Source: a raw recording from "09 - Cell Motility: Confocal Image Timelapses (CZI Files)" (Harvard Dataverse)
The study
Live cells with a constitutive red reporter were imaged hourly in hydrogels (3D culture inferred). Cell type, species and gel composition are not stated. Conditions are Control, Stiff and CondMed (inferred: untreated, stiffened gel, conditioned medium), each with three gels and three fields per gel, in four sessions on 17-20 May 2023.

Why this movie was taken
It is one of many routine recordings made for cell tracking, not chosen for an event. It shows Control, gel 3, field 1, labelled hours 65-74 (file clocks suggest up to 1 h earlier; what hour 0 marks is unknown). 10 frames, 1 h apart; confocal, 10x/0.30. Both panels show the same 639 µm field at 1.07 µm/pixel. Left: red reporter in grey, maximum projection of 27 planes (nominal step 5.67 µm). Right: the same signal in red over brightfield, middle plane only, used to track gel drift. Drift is uncorrected, so motion shared by the whole field is gel or stage drift; cells can brighten or fade by entering or leaving the imaged depth. Lack of red does not mean lack of reporter. Bright parts saturate; contrast is fixed within the movie. Large round outlines are unidentified.

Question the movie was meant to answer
Do individual cells move or change shape over 9 h in a control hydrogel, beyond any drift of the gel?

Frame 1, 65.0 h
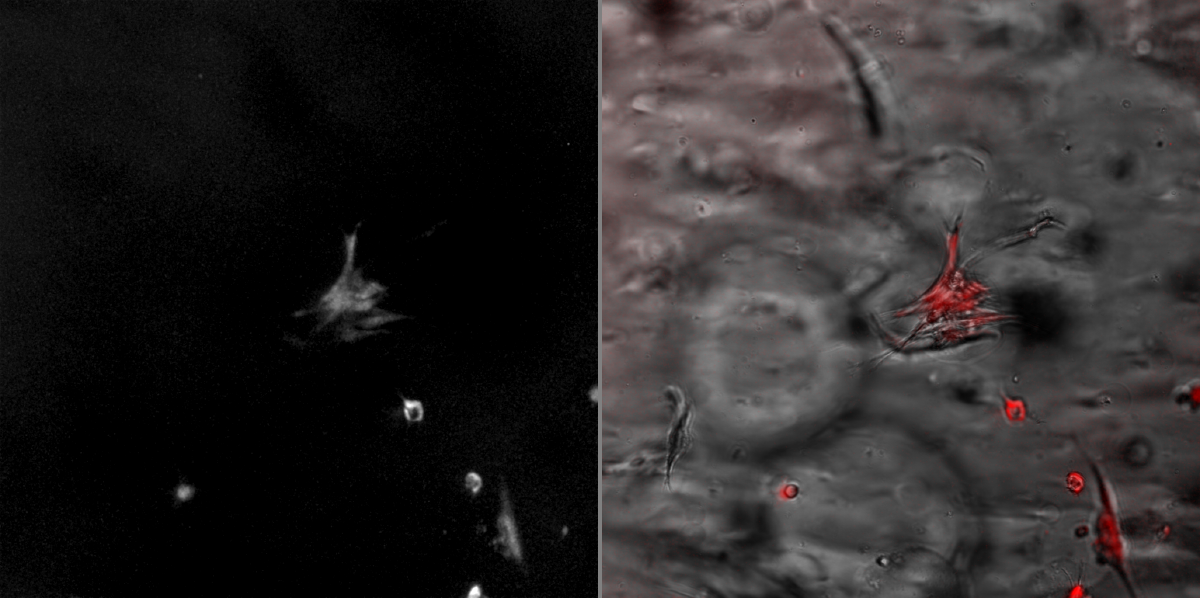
Cells embedded in a hydrogel are being tested for whether they migrate or remodel their shape in the untreated control gel. In other 3D gels, mesenchymal-type cells push out actin-driven protrusions, grip adhesive sites through integrins and pull with actomyosin. The body advances only if the mesh yields, is degraded or has pores wide enough. Whether this gel offers such adhesion or degradability is not stated.

By 65 h the population is mixed. At the centre, a cell, or more likely several overlapping cells, has spread over roughly 120 µm, with tapered processes pointing in several directions. That shape implies anchorage and probably traction on the matrix. A spindle-shaped cell nearby is polarised along one axis. Other elongated cells show in brightfield with little or no reporter signal, so reporter tracking alone will miss part of the population.

Several compact, rounded bodies about 20 µm or less across carry intense reporter, perhaps because their cytoplasm is thick and concentrated. They could be unspread, confined, dividing or dying cells, and one frame cannot separate these. One keeps a short, thin extension, so it may not be wholly inactive.

Shape shows that some cells have engaged the gel, but not that they are moving. The next hours must show displacement relative to neighbours, or protrusions growing and retracting.

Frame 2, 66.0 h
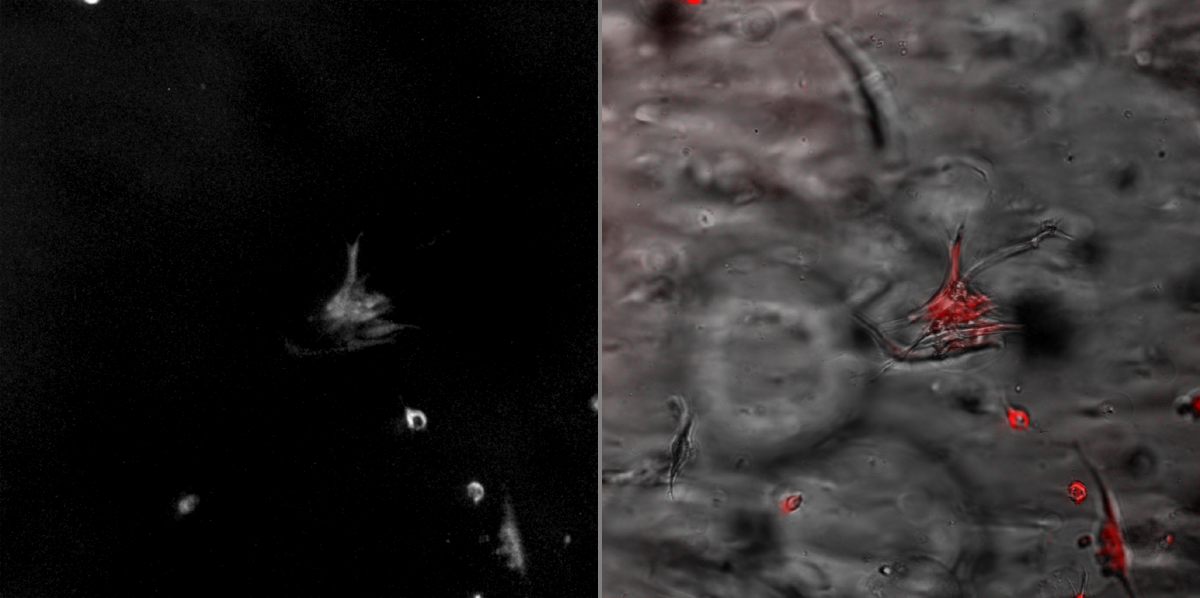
The central cells are remodelling their processes without clearly moving their bodies. Nearly everything, including cells and gel texture, shifted together by about 11 µm, so the gel or stage drifted. Drift also explains the bright cell appearing at the upper edge.

Relative to that drift, the dark, elongated cell under the reporter-bright one lengthened its bent process by roughly 25 µm toward the large round outline, while the process's root stayed put, and reporter along it roughly doubled. Actin-driven protrusion probably extends it, although an axial shift could have exposed a process already there. The bright cell meanwhile drew its cytoplasm back by about 5-10 µm along its process on the same side, leaving a thin strand, perhaps a retraction fibre held by adhesions while actomyosin pulls. Its opposite, stalk-like process also thinned, losing about a third of its reporter while the compact cells kept theirs. Extension in one process and withdrawal from others could come from neighbouring cells or from one multipolar cell.

The rounded cells were carried with the gel, so they show no migration yet.

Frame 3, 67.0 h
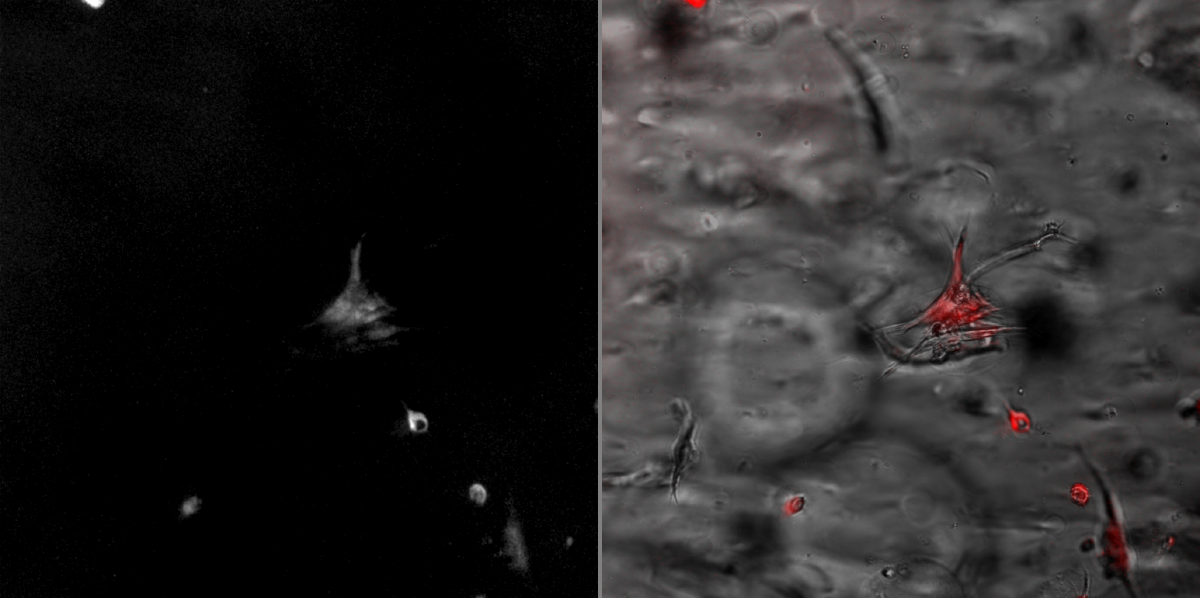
The central cells are cycling their protrusions rather than migrating: the two clearest changes of the last hour have partly reversed, while the cell bodies stay put apart from a shared drift of about 4 µm. The reporter-bright cell has pushed its cytoplasm back out by roughly 5-8 µm along the thin strand it left, forming a broad taper. This supports the strand as an anchored track, with adhesions probably persisting there so that actin-driven re-extension can follow contraction. The bent process of the dark cell, by contrast, has drawn back about 10 µm and its reporter has faded to about a third, so its advance was not sustained, although tilt or a focal shift could contribute.

The spindle cell has lost about half of its reporter relative to the compact cells, while its brightfield outline holds. Leaving the imaged depth, or leaking reporter through a damaged membrane, could both do this.

The teardrop cell's thin extension is about 8 µm longer, which points to polarised cytoskeletal activity and makes a dead cell less likely. The strand beside the reporter-dim cell near the opposite margin, already present as a blur, is coming into focus rather than growing.

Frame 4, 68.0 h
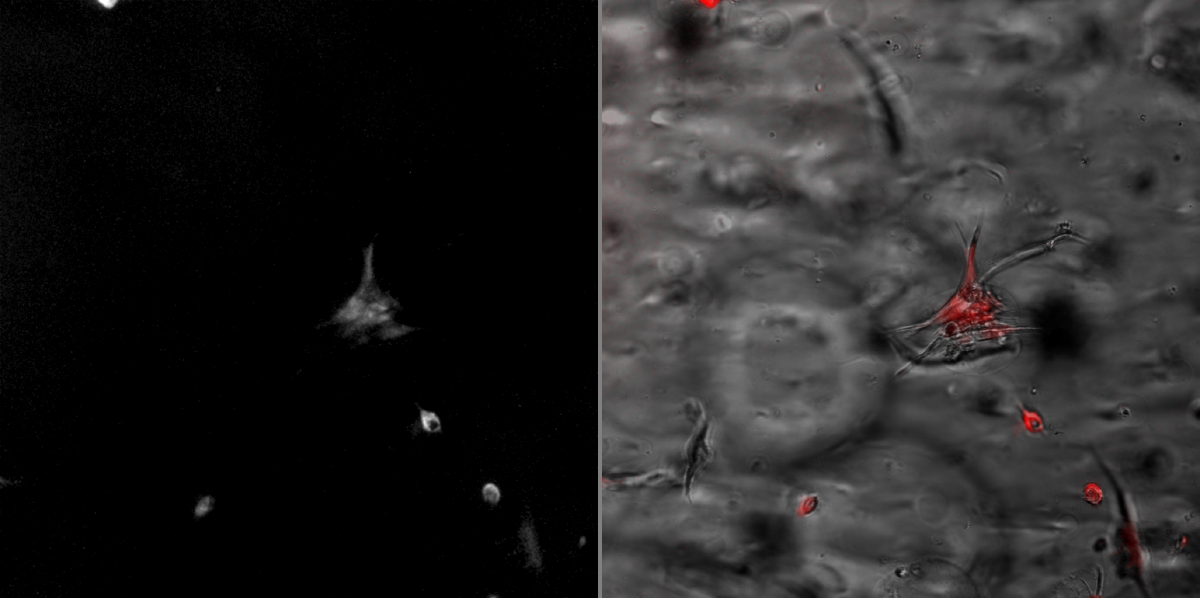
The central cells are holding their anchorage this hour. Everything moved together by about 14 µm, and once that drift is subtracted, the cell bodies stay within a few micrometres of their 67 h positions. The reporter-bright cell keeps its broad taper, so the earlier re-extension has lasted at least an hour. That fits a stable balance between actomyosin tension and adhesions, although an unyielding mesh could hold the cell equally well. The forked strands at its opposite tip, already present, stand out more sharply, probably through a slight focal change.

The dark cell's bent process has drawn back a little further, to about its 65 h length, so its excursion at 66 h was transient. Reporter along it and along that cell's underside has dropped out of detection, and the spindle cell has lost about half of its remaining signal. The compact cells dimmed by only about an eighth, so both losses exceed the general dimming and may share one cause, such as both lying near the edge of the imaged depth.

The teardrop cell keeps its tail without net displacement, and the other rounded cells ride with the gel. Drift has also brought a reporter-positive stretch of the marginal strand into view, so this is probably a process of a cell lying mostly outside the field.

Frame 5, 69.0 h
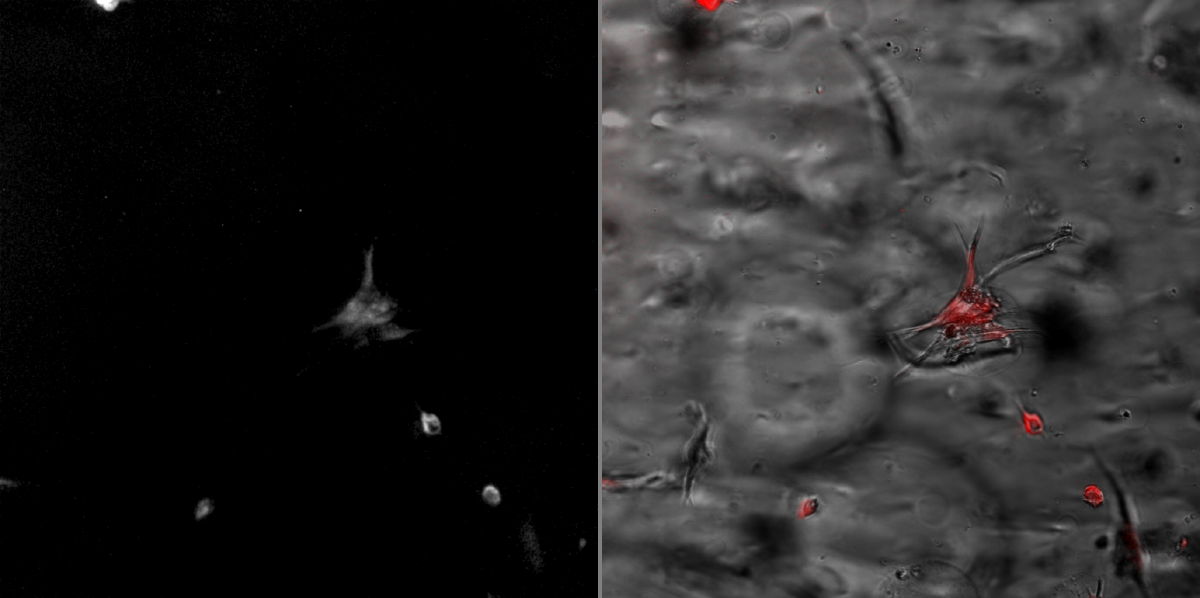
The reporter-bright central cell is still feeding cytoplasm into an existing anchored process rather than migrating. Shared drift was only about 1-2 µm, so this hour is easier to read. Its reporter-filled taper now reaches roughly 8-10 µm further along the strand toward the large round outline, while the strand itself stays put. Because reporter in the compact cells is slightly dimmer than an hour ago, brighter detection cannot explain the gain. It extends the refilling that began at 67 h, probably through actin assembly and cytoplasmic flow along the adherent strand, with little new matrix invaded. The stalk on the opposite side stays thin, and the forked strands at its tip persist, which supports stable anchorage there.

The bent process of the dark cell keeps its position without detectable reporter; a very faint reporter line nearby belongs to a straight process that crosses it. The spindle cell's reporter has halved again, to about a tenth of its 65 h level, so its loss is sustained.

The teardrop cell keeps its tail around a reporter-poor interior about 10 µm wide, unchanged in size since 65 h, which fits a nucleus excluding the reporter or a vacuole. The other rounded cells show no independent movement.

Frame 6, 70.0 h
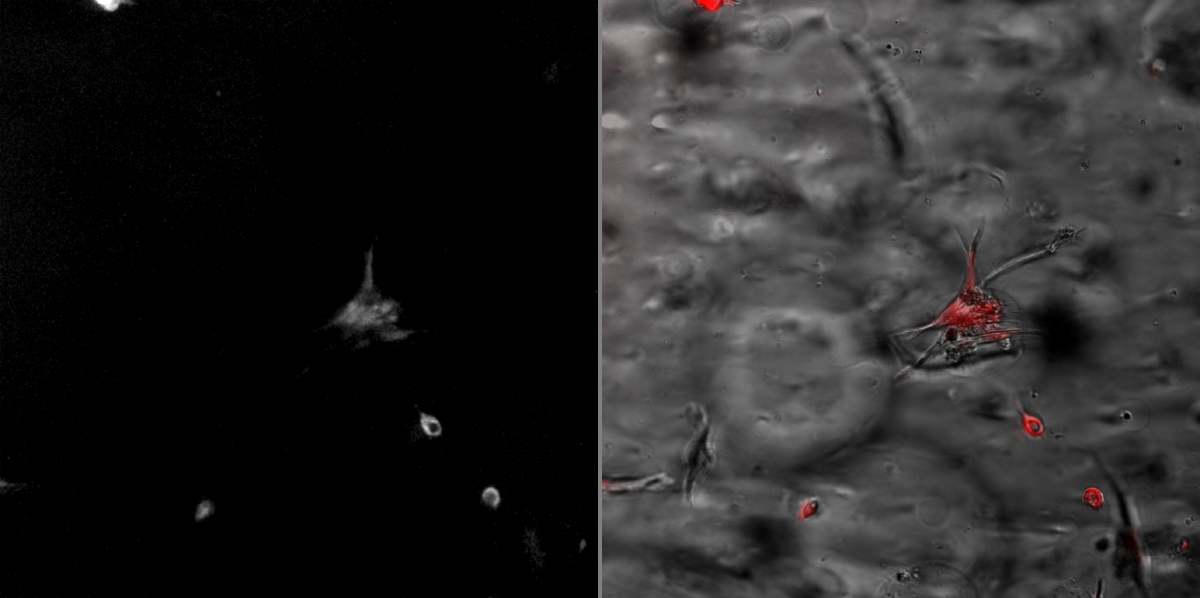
The reporter-bright central cell has pulled its cytoplasm back again, so the refilling seen at 69 h was reversible. With shared drift of only about 2 µm and almost unchanged brightness in the compact cells, its reporter-filled taper toward the large round outline shortened by roughly 5-10 µm, while the unlabelled strand beyond it stayed in place. This resembles the 66 h retreat along the same strand. Actomyosin contraction against persistent adhesions probably drives it, leaving a retraction fibre, though thinned cytoplasm may simply have fallen below detection. The stalk on the opposite side has also thinned further, so the taper's cytoplasm has not visibly gone there. The fork holds and the body does not advance, so the cell is exploring from a fixed base.

The bent process of the dark cell remains in place. The teardrop cell looks smoother and more oval, and the visible part of its tail is about 4 µm shorter, consistent with shape change without migration. The other rounded cells ride with the gel.

The spindle cell's reporter is almost gone, although its blurred outline remains. Faint reporter newly visible near the far upper corner probably marks a cell entering the imaged depth, so a slow axial drift may be carrying one out as it brings the other in.

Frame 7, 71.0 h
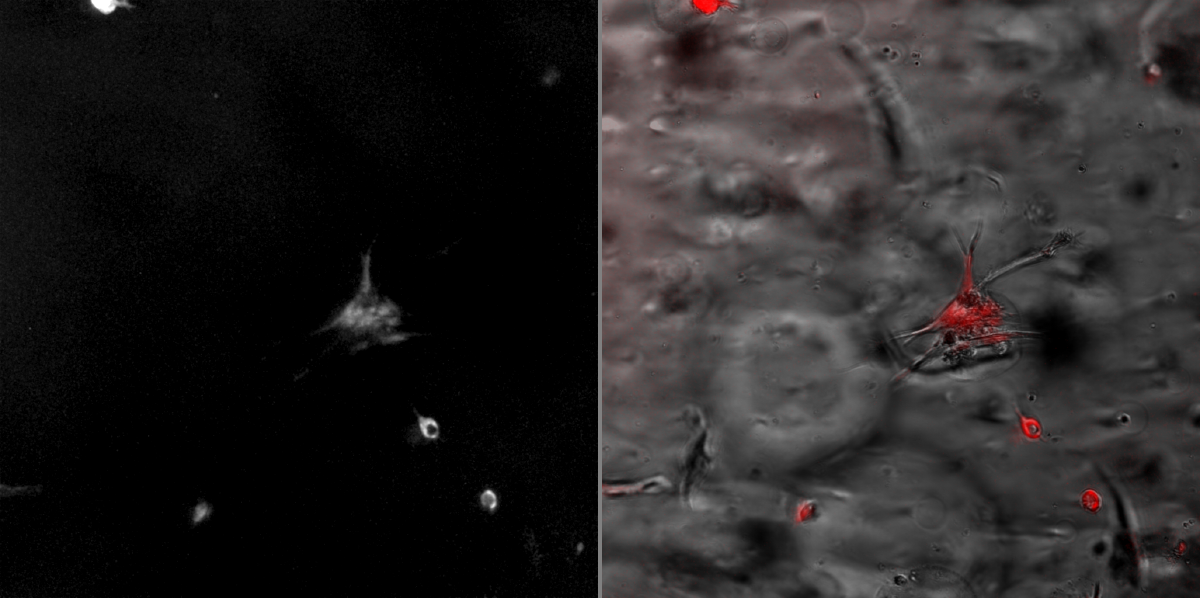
The central cells stay anchored, and much of this hour's apparent outgrowth comes from a general rise in detected reporter. All compact cells brighten by about a third to two fifths and background haze rises; other gels imaged in the same hours brighten together, so the cause is shared by the session rather than biological. After a drift of about 3-4 µm, the reporter-bright cell's taper reaches roughly 5-10 µm further, and faint signal returns near the far end of the long process. Compared with 65 h, when the compact cells were equally bright, the taper is still about 7-11 µm longer and the opposite stalk holds only about two fifths of its former reporter. Cytoplasm has therefore probably shifted from the stalk, and some may have entered the taper.

Reporter also grows along the straight process that crosses the dark cell's bent one, while the bent process itself stays unlabelled and is blurring. The spindle cell does not recover, so the dimming of the earlier hours cannot explain its loss. The marginal strand holds its reporter and the upper-corner cell brightens more than the general rise, as if moving into depth.

The teardrop cell's visible tail lengthens by about 6 µm, perhaps partly because it is easier to detect. The rounded cells ride with the gel.

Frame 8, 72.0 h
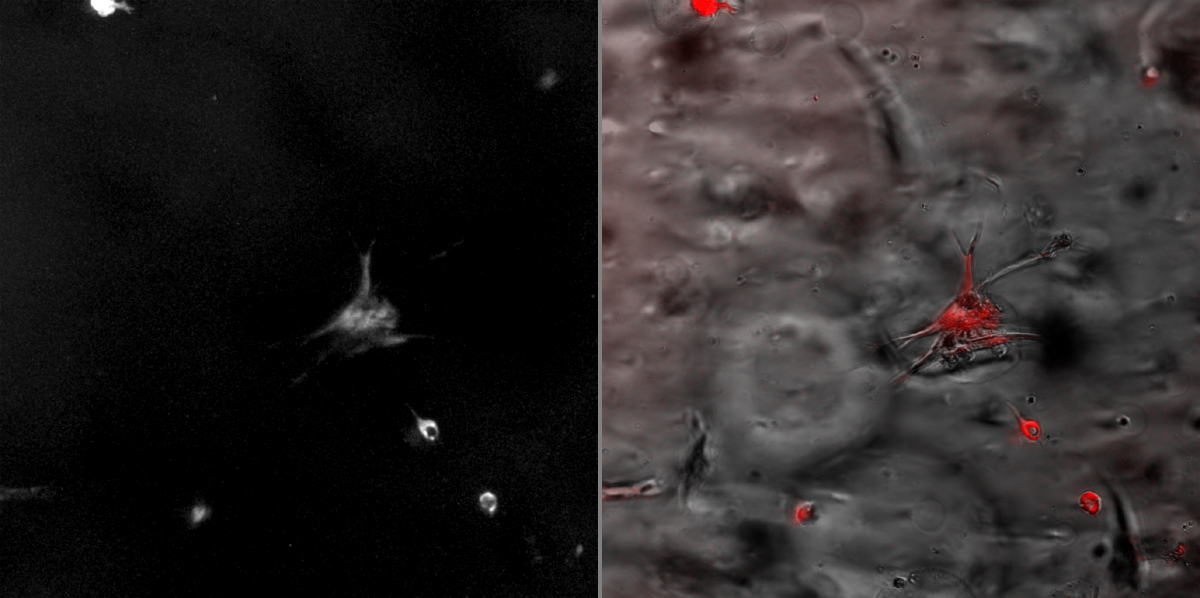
The central cells remain anchored. Reporter rises by another fifth in the compact cells and haze grows, again together with other gels imaged in the same hours, so faint processes become easier to see without having grown. After a shared drift of about 2-3 µm, the reporter-bright cell's taper reaches only about 3-7 µm further toward the large round outline, little more than better detection would give. Reporter in the thin fork at the opposite tip rises by more than the compact cells do, so some cytoplasm may be refilling the strands there, although faint signals also cross the detection limit abruptly. Reporter strengthens near the far end of the long process and in the marginal strand too.

The straight process crossing the dark cell's bent one keeps its new reporter, most visibly nearer the cluster. The bent process remains unlabelled and is losing focus, so its tip can no longer be followed securely.

The teardrop cell's tail is at its clearest, about 2 µm longer than at 71 h, while its body only rides with the gel. Actin-driven extension from a stationary body is plausible, although better detection or a tilted tail coming into focus could look similar. The other rounded cells show no independent migration.

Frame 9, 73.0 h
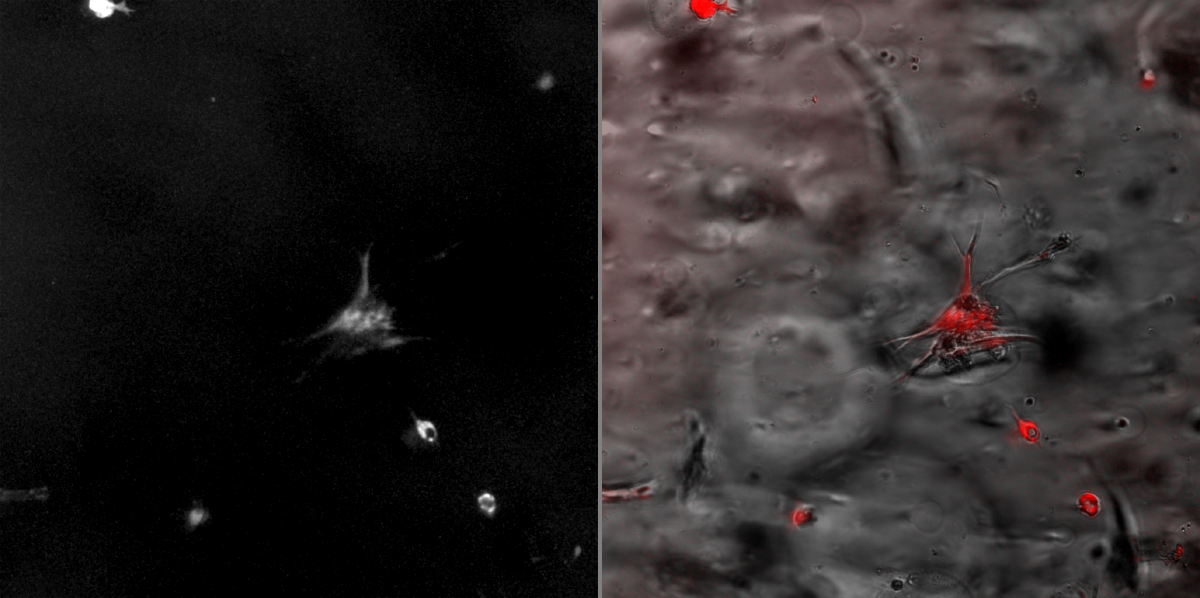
The central cells keep their footing, and little changes this hour. After a shared drift of about 2 µm, the reporter-bright cell's taper reaches almost the same point along its strand as at 72 h, within about 1-2 µm without brightness correction. The fork at its opposite tip keeps its reporter. The compact cells are about as bright as an hour ago and haze is slightly stronger, so this comparison is cleaner than the last two. The process gains seen at 72 h have largely lasted, yet they have not continued, which fits cytoplasm held within anchored strands better than a front advancing through the gel.

The dark cell's bent process is now blurred and carries no detectable reporter; the faint line near its end belongs to the straight process crossing it. The upper-corner cell brightens much more than the compact cells, consistent with continued entry into the imaged depth.

The teardrop cell's visible tail is about 3 µm shorter than at 72 h, so that tail is still changing length around a stationary body. Its reporter-poor interior keeps its width of about 10 µm, as a nucleus or stable vacuole would. The other rounded cells ride with the gel, so anchorage and local remodelling continue without visible migration.

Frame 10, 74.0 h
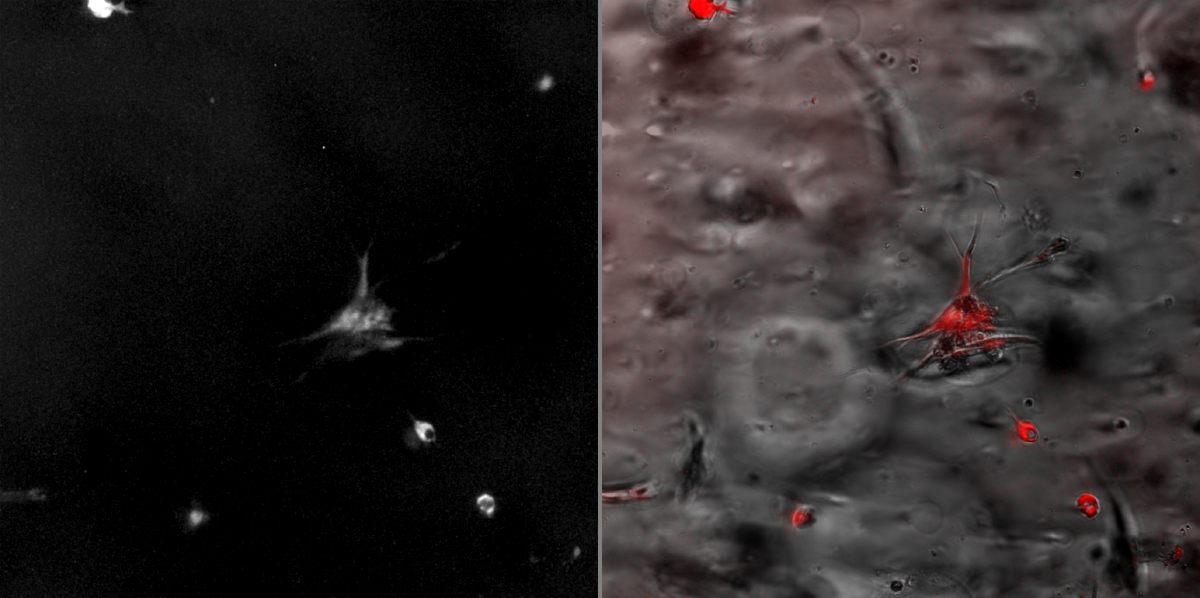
The central cells finish the recording still anchored, with no net advance of their bodies. Shared drift is only about 1-2 µm, and the taper strand and fork keep their places, while the bent process is too blurred to follow. In the reporter-bright cell the main taper gains only about 1-3 µm; fainter signal reaches a few micrometres further. The compact cells hold their brightness, so this may be slight further filling of an existing strand, but it is near the measurement limit. Reporter near the far end of the long process strengthens a little.

The teardrop cell keeps its tail, now about 2 µm shorter, around a stationary body, and the other rounded cells ride with the gel. The spindle cell still shows no reporter although every compact cell has regained its brightness, whereas the upper-corner cell is the brightest it has been.

Over 9 h, then, these cells remodel processes but show no visible lateral migration beyond drift. The bright cell's taper ends longer than it began and its opposite stalk thinner, suggesting cytoplasm shared differently among fixed processes. Stable adhesion or a confining mesh could hold the body in place; hourly imaging could miss brief cycles, and vertical movement remains untested.

